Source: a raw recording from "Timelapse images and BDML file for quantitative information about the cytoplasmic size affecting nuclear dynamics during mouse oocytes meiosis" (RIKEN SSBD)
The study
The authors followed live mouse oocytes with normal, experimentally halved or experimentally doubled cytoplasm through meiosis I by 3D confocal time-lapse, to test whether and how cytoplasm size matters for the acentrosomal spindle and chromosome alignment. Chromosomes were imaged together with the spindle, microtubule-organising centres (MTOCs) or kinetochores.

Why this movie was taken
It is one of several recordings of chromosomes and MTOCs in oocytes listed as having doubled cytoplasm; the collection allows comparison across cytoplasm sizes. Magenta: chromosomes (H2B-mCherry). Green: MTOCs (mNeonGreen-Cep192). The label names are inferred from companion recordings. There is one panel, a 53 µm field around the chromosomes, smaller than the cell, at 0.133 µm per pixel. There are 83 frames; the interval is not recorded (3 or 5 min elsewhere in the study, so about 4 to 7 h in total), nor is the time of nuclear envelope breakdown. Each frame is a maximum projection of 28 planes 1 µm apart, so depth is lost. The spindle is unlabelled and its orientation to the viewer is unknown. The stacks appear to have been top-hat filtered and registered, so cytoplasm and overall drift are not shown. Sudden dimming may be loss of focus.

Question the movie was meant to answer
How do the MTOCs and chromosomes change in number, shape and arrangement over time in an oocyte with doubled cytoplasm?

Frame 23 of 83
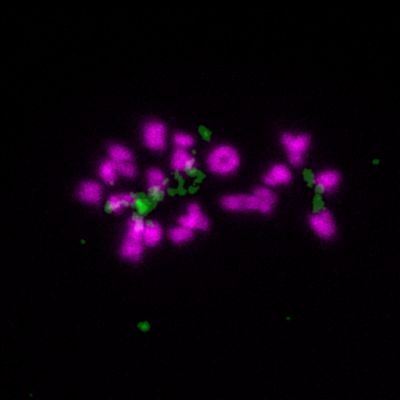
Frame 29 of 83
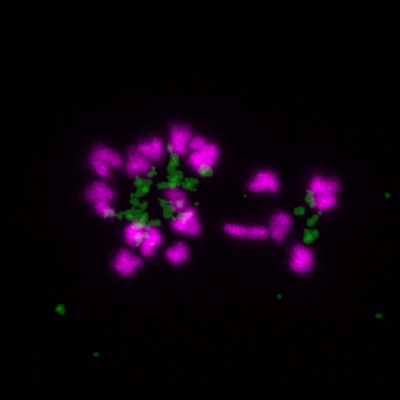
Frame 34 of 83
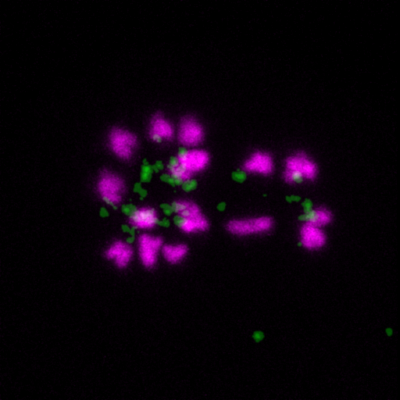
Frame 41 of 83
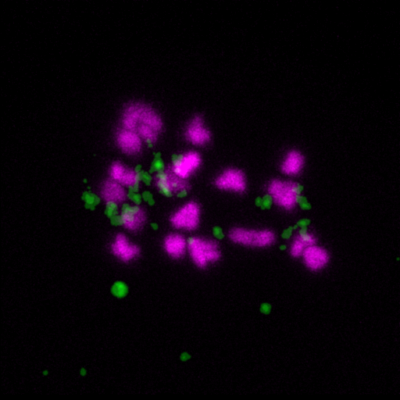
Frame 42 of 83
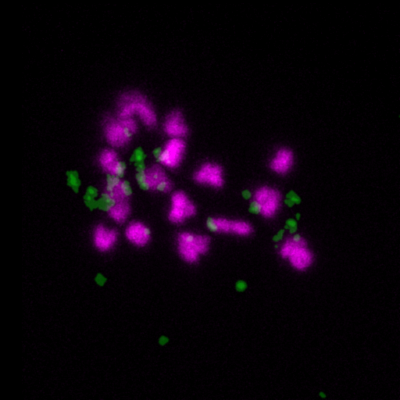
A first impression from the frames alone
One bivalent looks stretched along the future spindle axis for about 30 frames before bipolarity. Seen: an elongated bivalent is already aligned with the inter-domain line around frame 17 and remains about 6 µm long and nearly parallel while most others are compact. A Cep192 focus then moves along it at frames 41-45, and it lengthens to about 7 µm as this happens. Established: stable bioriented attachment normally develops gradually in mouse oocytes. Inference: it may bridge the two domains and be under early tension, or it may lie on a microtubule bundle that serves as an MTOC track. A persistent edge-on view remains possible.

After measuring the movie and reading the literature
An early chromosome pair bridges two half-built poles
In one mouse egg cell with doubled cytoplasm, one chromosome pair stays long and thin along the line between two early clusters of spindle-organising material for about 30 frames, and two of three other doubled cells show similar shapes; whether it is being pulled from both sides was not tested.

The deciding tests for this finding, kinetochore spacing, microtubules and 3D shape, cannot be run on these two-colour projections. What follows establishes a shape and an orientation; force and attachment are untested.

In this doubled oocyte, chromosomes and MTOCs first separate into two unequal groups about 20 µm apart. One bivalent between them appears as a rod from frame 17 to about 46. In the 20 frames where it stands clear it is 6.17 +/- 0.28 µm long and 1.8 µm wide, or 5.2-6.1 µm by an independent line profile. Compact objects have a median of 3.8 µm. In 20 of 20 frames the rod lies within 11 degrees of the line joining the domains, and it follows that line as it turns. The observation is real.

Several measurements limit it. A second bivalent in the same gap stays compact. Rod length does not follow domain separation, and the lengthening to 7 µm lasts two frames. The rod is longer than the late median of 5.3 µm, so it may be a large chromosome pair. A Cep192 focus moves about 8 µm along the rod in frames 41-45, but a brighter focus drifts the same way beside it; ordinary MTOC sorting (PMC4501430) is enough.

Similar shapes occur in 2 of 3 other doubled movies. In L7, 43 of 95 gap objects were elongated, all within 20 degrees of the axis, in 21 of 22 frames; Figure3A_doubled gave 7 of 39. L12 gave only 6 of 60, and the control 1 of 10 in five frames. These are object-frames, not separate bivalents. No effect of cytoplasm size is shown.

Could projection make it? Tilt can only shorten an object, so a compact bivalent would not become long, but an edge-on ring could look thin. The one visible ring is 4.3-4.7 µm across, shorter than the rod, yet sizes differ between chromosomes and depth is lost. Overlap of two objects is unlikely over 30 frames. Filtering and registration are unlikely to produce one aligned rod beside a compact neighbour.

Early two-sided pulling is the leading explanation, at about 60%. 'Before bipolarity' should read 'before the final poles'. The likely source paper could not be read. The nearest paper opened, PMC12457643, reports that partly bipolar spindles stretch inner but not outer bivalents. What is left as new is one clear example in a doubled oocyte; guidance of MTOCs by the bridge rests on one focus over five frames.

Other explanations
1) Aligned along a microtubule bundle without two-sided attachment (about 20%). For: an MTOC focus runs along it in frames 41-45. Against: foci also drift beside it; it does not readily explain the length, unless the pair is large. Untested: no microtubule label.
2) A relaxed ring or naturally long bivalent seen edge-on (about 15%). For: depth is lost; a ring bivalent is visible in frames 19-26; the rod may be a larger chromosome. Against: that one ring is 4.3-4.7 µm across while the rod is 6.0-7.0 µm with a comparable cut; the view must persist while the line turns about 25 deg. A stretched ring seen edge-on remains compatible with the main reading.
3) Projection overlap or two chromosomes in a row (about 5%). Against: one smooth bar through about 30 frames.
4) Caused by doubled cytoplasm: not testable here and not claimed.

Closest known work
Nearest, opened: PMC12457643 (passages read), Kif11-haploinsufficient mouse oocytes with the same labels. Partly bipolar spindles stretch inner but not outer bivalents; it cites Takenouchi et al 2024 (not opened) that inner chromosomes stretch earlier in normal oocytes in late prometaphase. Same: selective stretching between poles, early. Left as new: only the single-bivalent example between two provisional domains in a doubled oocyte.
PMC4501430 (passages read): MTOC fragments separate and are sorted to two poles; covers the moving foci, not a track along a bivalent.
PMC12214816 (passages read): its abstract says MPS1 promotes bipolarisation before stable attachment; relevant to timing.
PMC6063951 (passages read): centromere-kinetochore stretch before spindle migration; about asymmetry.
PMC5797964 (passages read): HSET excess scatters chromosomes from pole to pole; different cause.
PMC7253481 (passages read): kinetochores needed for bipolarisation; no such event in those passages.
PMC5716262 and PMC11520954 not in the collection.

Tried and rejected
Lengthening with MTOC passage: 2 frames only, no relation to domain separation. MTOC travel unique to the rod: rejected. Peculiar to this oocyte: rejected, L7 shows more. Cytoplasm-size dependence: not testable, 5 usable control frames. Main-movie gap enrichment as independent evidence: withdrawn, since nearly all hits are the one rod. Rod fits at 27-28 and 46-50 merged with neighbours and were discarded. The two-cluster fit places the rod anywhere from 0.17 to 0.75 between domains, so gap fractions are approximate. No tool calls remained for further tests at resubmission.

